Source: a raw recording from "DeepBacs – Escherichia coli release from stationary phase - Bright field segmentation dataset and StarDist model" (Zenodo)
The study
The authors recorded live wild-type E. coli MG1655 (CGSC #6300) from an overnight culture, on release from stationary phase, and hand-annotated bright-field images to train a StarDist network to outline cells.

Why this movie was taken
It is stage position 5 of seven live-cell time series from one acquisition. All positions share one condition, with no separate control; this field was not chosen for any particular event. Greyscale is transmitted light in one focal plane (100x 1.49 NA oil objective); there is no fluorescent marker. Single panel, 20 frames at a nominal 2 min interval, 0 to 38 min from the start of imaging. The field is 480 x 480 px, about 51 µm wide at the authors' 0.106 µm per pixel (the file header says 0.158). The delay between release and the first frame, medium, mounting and temperature are unknown; no stimulus during imaging is recorded. Frames were stabilised with StackReg and centre-cropped, so original drift is not preserved. Contrast is fixed. Focus varies across the field and between frames, changing how dark or sharp cells look. A dark smudge at upper left and specks that recur across fields are probably dirt in the optics.
Question the movie can be used to ask: what, if anything, changes in the size, shape, number or position of individual cells over this period?

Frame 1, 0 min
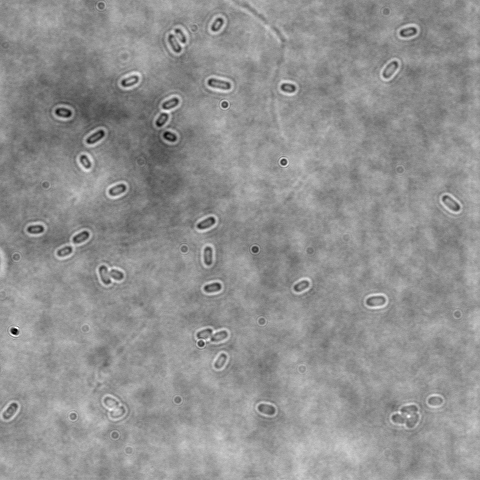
These are wild-type *E. coli*, single rod-shaped cells each bounded by two membranes with a peptidoglycan wall between them that sets their shape. In stationary phase, starved *E. coli* are known to keep dividing for a time with little growth, which leaves short rods. RpoS-driven gene expression then makes them stress-resistant, and ribosome synthesis falls. When nutrients return, cells typically rebuild ribosomes and metabolism, with or without a visible lag. They then insert new wall along the cylinder and lengthen before FtsZ-directed division at midcell. Width is nearly constant in steady growth, but overnight cells resuspended in fresh medium can also widen, about 30 min ahead of lengthening (PMC13018629). The movie can test whether individual cells make that transition within 38 min, although the time already elapsed since release is unknown.

At the start the cells still look stationary-phase: about 37 short, smooth rods, mostly around 1.5 to 2.5 µm long, with no clear midcell constriction. The length differences may reflect where each cell stopped in its cycle. Most lie apart, with a few touching pairs, some angled and one side by side, and groups of three. The pairs could be sisters from a last division or cells that settled together, which one frame cannot settle. Bright field reports refraction, so darker cells need not be more active, and growth must be judged from length over time.

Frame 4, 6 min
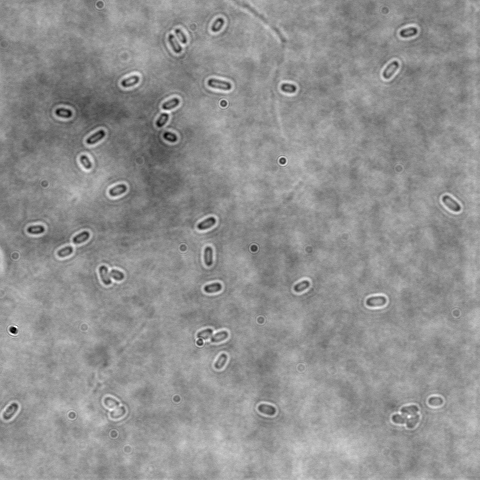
The cells have not visibly left their resting state. The same 37 rods are present after 6 min and no midcell constriction appears. Among the 24 rods clear enough of neighbours to measure, length rises by only about 0.04 µm on average and width by about 0.02 µm, so growth cannot yet be told from a small focus change. The touching pairs and the cluster of three keep their arrangement to within a few degrees.

The small change does set a limit. A 2 µm rod doubling every 20 min would add roughly 0.4 to 0.5 µm in this time, enough to show, so fast steady-state elongation is not under way. No measured rod gains more than about 0.1 µm. This fits lag or a very slow start, when cells are probably rebuilding ribosomes and metabolic enzymes with little visible change in the envelope, but cells that are still starved or not viable would look the same.

No cell swims or tumbles, so the cells are probably held against the mount; stabilisation could hide a drift shared by the whole field.

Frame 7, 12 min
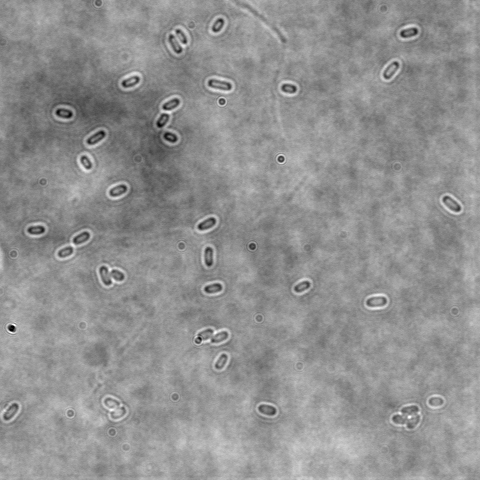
The first hint of recovery is marginal: at 12 min all 24 measurable rods are slightly longer than at the start, by about 0.06 µm or 3% on average. They are also about 0.04 µm wider, so slight swelling, early wall growth and a focus change cannot yet be separated. The same 37 rods remain, none pinches at midcell, and none lyses.

Twelve minutes tighten the limit on growth. A 2 µm cell doubling every hour would have added about 0.3 µm since the start, whereas the largest measured gain is about 0.15 µm, so the cells are elongating much more slowly than that, if at all. The touching cells are not yet informative: in the two angled pairs the long axes have closed by only about 4 to 5°, little more than the turn of some lone rods, and the groups of three keep their angles. Lag still fits, with cells probably rebuilding ribosomes before inserting much new wall, as does a very slow start to growth.

The optical specks shift together by about 0.3 µm relative to the cells. This suggests the whole sample drifted and was realigned, and that no cell moved on its own.

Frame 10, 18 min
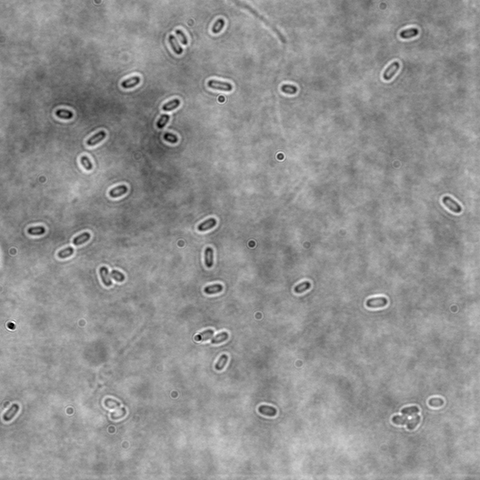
The cells are now beginning to elongate. At 18 min all 24 measurable rods are longer than at the start, by about 0.11 µm or 5% on average, while width has risen only about 0.06 µm. Defocus should add about equally to both, so part of this gain is probably new length. None of the 37 rods constricts at midcell, so division has not resumed.

The pace is slow. A 2 µm cell doubling every hour would have gained about 0.45 µm, so fast growth is excluded; the measured gain corresponds to a doubling time of roughly four to five hours. Possibly ribosomes are still being released from hibernation and biosynthesis has yet to supply much wall precursor, or nutrients or temperature limit the rate.

Two angled pairs are also closing: their long axes have come about 10° nearer to parallel since the start, mainly because one cell of each pair swings while its partner turns less. The cells probably pivot on their contact as they grow or as their hold on the mount changes.

The dark dot now overlying one pole of another touching pair is probably not a forming inclusion, because it shifts with the optical specks while the cell stays put.

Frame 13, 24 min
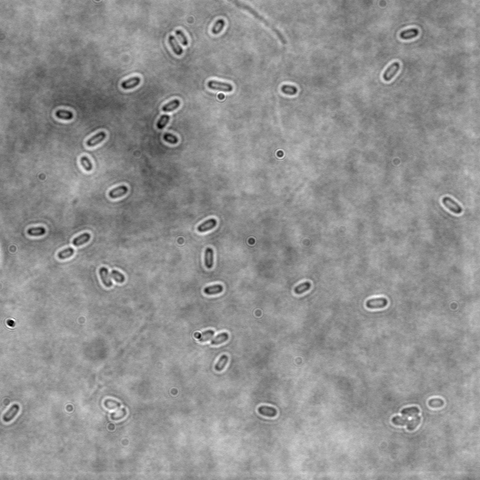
The cells continue a slow elongation through 24 min: all 24 measurable rods are longer than at the start, by about 0.15 µm or 6 to 7% on average, roughly twice the gain in width. The same 37 rods remain and none constricts at midcell, so cell mass is probably rising without any return to division.

Had a 2 µm cell been growing since the start with a two-hour doubling time, it would now be about 0.3 µm longer, about twice what is measured. Growth is therefore real but slow, and no measurable rod stands out as fully arrested. The steady outlines give no sign of the shrinkage expected from plasmolysis, or of lysis, so envelopes remain intact as they enlarge.

The two angled pairs keep closing, by a further 7 to 9° since 18 min. A shorter cell swings toward the axis of its longer neighbour, which hardly turns. Lone rods do not turn comparably, so contact between cells is probably what steers the rotation.

The dark dot has slid further along the pole of its pair while the cell keeps its place, which strengthens the reading that it lies in the optics.

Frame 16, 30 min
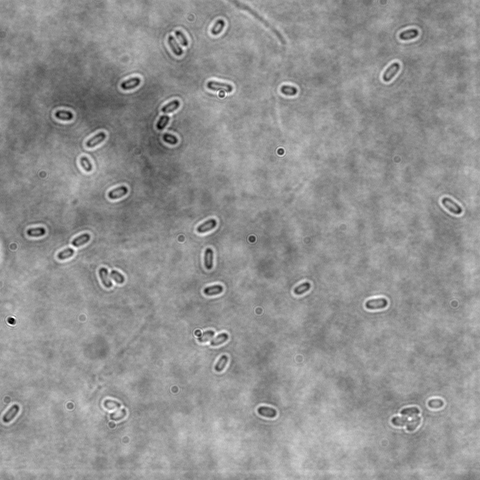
The cells are still lengthening, and the gain now stands well clear of focus: at 30 min the 24 measurable rods average about 0.2 µm, or 9%, longer than at the start, and 23 of them have gained more than 0.1 µm. Width has grown by less than half as much. Insertion of new wall along the cylinder is the likely cause, although bright field does not report the wall itself. The doubling time is still around four hours, and no early riser races ahead of the rest.

The two angled pairs continue to fold toward side by side, one by about 8° since 24 min and the other by only 2°. The groups of three nearly hold their arrangement.

Even the longest rod, which might be expected to be nearest division, lengthens without showing a septum. Elongation has thus resumed ahead of visible division, although length alone does not reveal its cycle stage. The round spot now overlapping its flank is unlikely to be a membrane bleb, because it moves with the optical specks while the cell stays put.

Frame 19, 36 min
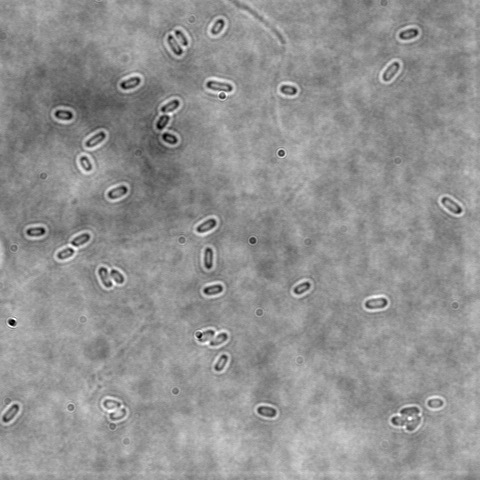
The cells have plainly resumed elongation by 36 min, though slowly. All 24 measurable rods are longer than at the start, by 0.13 to 0.36 µm and about 0.25 µm or 11% on average, against a width gain near 0.09 µm. None of the 37 rods constricts at midcell.

The average corresponds to a doubling time near four hours. Lengthening along the axis is a little faster in this half of the movie than in the first, as expected if biosynthetic capacity is being rebuilt, but the acceleration is small. The slight widening could be true swelling, which in other work accompanies release into rich medium (PMC13018629), or a refractive or focus effect. Nutrients, temperature or incomplete recovery could each limit the rate, and only a longer recording or an activity reporter could separate them.

In the two angled pairs the axes are now only about 20 to 24° apart, against about 46 and 53° at the start. The round spot has shifted off the body of the longest rod with the other optical specks, leaving a smooth flank and further weakening the bleb reading.

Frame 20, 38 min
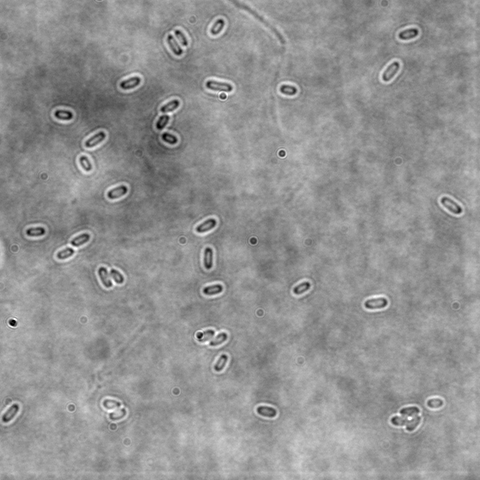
The cells finish the movie longer than they began it and still undivided. The last 2 min add only about 0.02 µm on average, too little to judge in any one rod, but they continue the trend: all 24 measurable rods are now longer than at 0 min, by about 12% on average, and none of the 37 constricts or lyses.

For the movie's question, size increases slowly, mainly along the long axis; shape stays a smooth rod; number is constant; and two angled pairs have swung toward side by side. The uniformity is informative. In other work, nearly all MG1655-like cells from a 12 h culture resumed growth immediately and together, taking about an hour to reach full speed, whereas older cultures contained delayed and nongrowing cells (PMC8858994). No fully arrested cell stands out among the measurable rods, so this field resembles the younger, uniformly recovering case, although its slower pace also points to some shared limit such as medium, temperature or incomplete recovery. Elongation has begun, but division has not.

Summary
*E. coli* sets its rod shape with a peptidoglycan wall. Starved cells become short and stress-resistant. On renewed feeding they are known to rebuild ribosomes and metabolism and insert wall along the cylinder, and FtsZ later divides them at midcell.

At 0 min this field holds about 37 short rods, mostly 1.5 to 2.5 µm long, some in touching groups. Over 38 min the same rods remain, with no constriction, division, lysis or swimming, but they slowly elongate. All 24 rods clear enough to measure lengthen, by 0.13 to 0.33 µm and about 0.24 µm (11%) on average, while width rises about 0.08 µm. The gain is marginal at 6 to 12 min, exceeds the widening from about 18 min, and corresponds to a doubling time near four hours. Meanwhile two angled pairs swing toward side by side. The cells are probably in the early, slow part of release from stationary phase: elongation has resumed, division has not.

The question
The movie answers most of it. Size increases slowly and mainly along the axis. Focus alone is an unlikely cause: defocus should widen and lengthen about equally, cells whose edge contrast barely changes lengthen as much as the others, and longer cells gain more in proportion to their length. Distances between lone cells stay constant, so magnification did not change. Three other fields of the same acquisition lengthen by a similar 11 to 13%. Number is constant and shape stays a smooth rod without septa. Position is fixed apart from drift shared by all cells, but orientation changes in some touching pairs.

Fast growth is absent. With unknown medium, temperature and delay since release, and no unfed control, the movie cannot say why growth is slow or whether the small widening is true swelling.

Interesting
1. The measurable cells elongate nearly in step, each by roughly 6 to 14%, with no outlier at rest. In other work, 12 h cultures regrow homogeneously while older ones leave delayed and nongrowing cells (PMC8858994), so this culture may have recovered as a young one. Confidence in the lengthening is high; the link to culture age is a guess. Sampling the culture after 12, 18 and 24 h would test it, and a fluorescent D-amino acid pulse would show where new wall enters.

2. In two angled pairs the long axes close from about 46 to 17° and from 53 to 24°, mostly because one cell swings by about 23°; lone rods turn 5° or less, and a third, offset pair turns less. *E. coli* daughters on agar slide side by side after division (PMC2818839), and polar adhesion can drive such rearrangement (PMC5856753). Here it happens without a new division, probably by growth against a contact or a loosening hold. Confidence in the rotation is high, in the cause low. Blocking elongation with mecillinam would show whether growth is needed.

3. Some rods have darker poles and a paler middle. Polar aggregates are one possibility, but in other work visible polar foci were absent from cells that regrew at once (PMC8858994), and here such rods do elongate. Nucleoid arrangement or refraction is at least as likely. Confidence is low; a focus series with DNA staining and an IbpA reporter would test it.

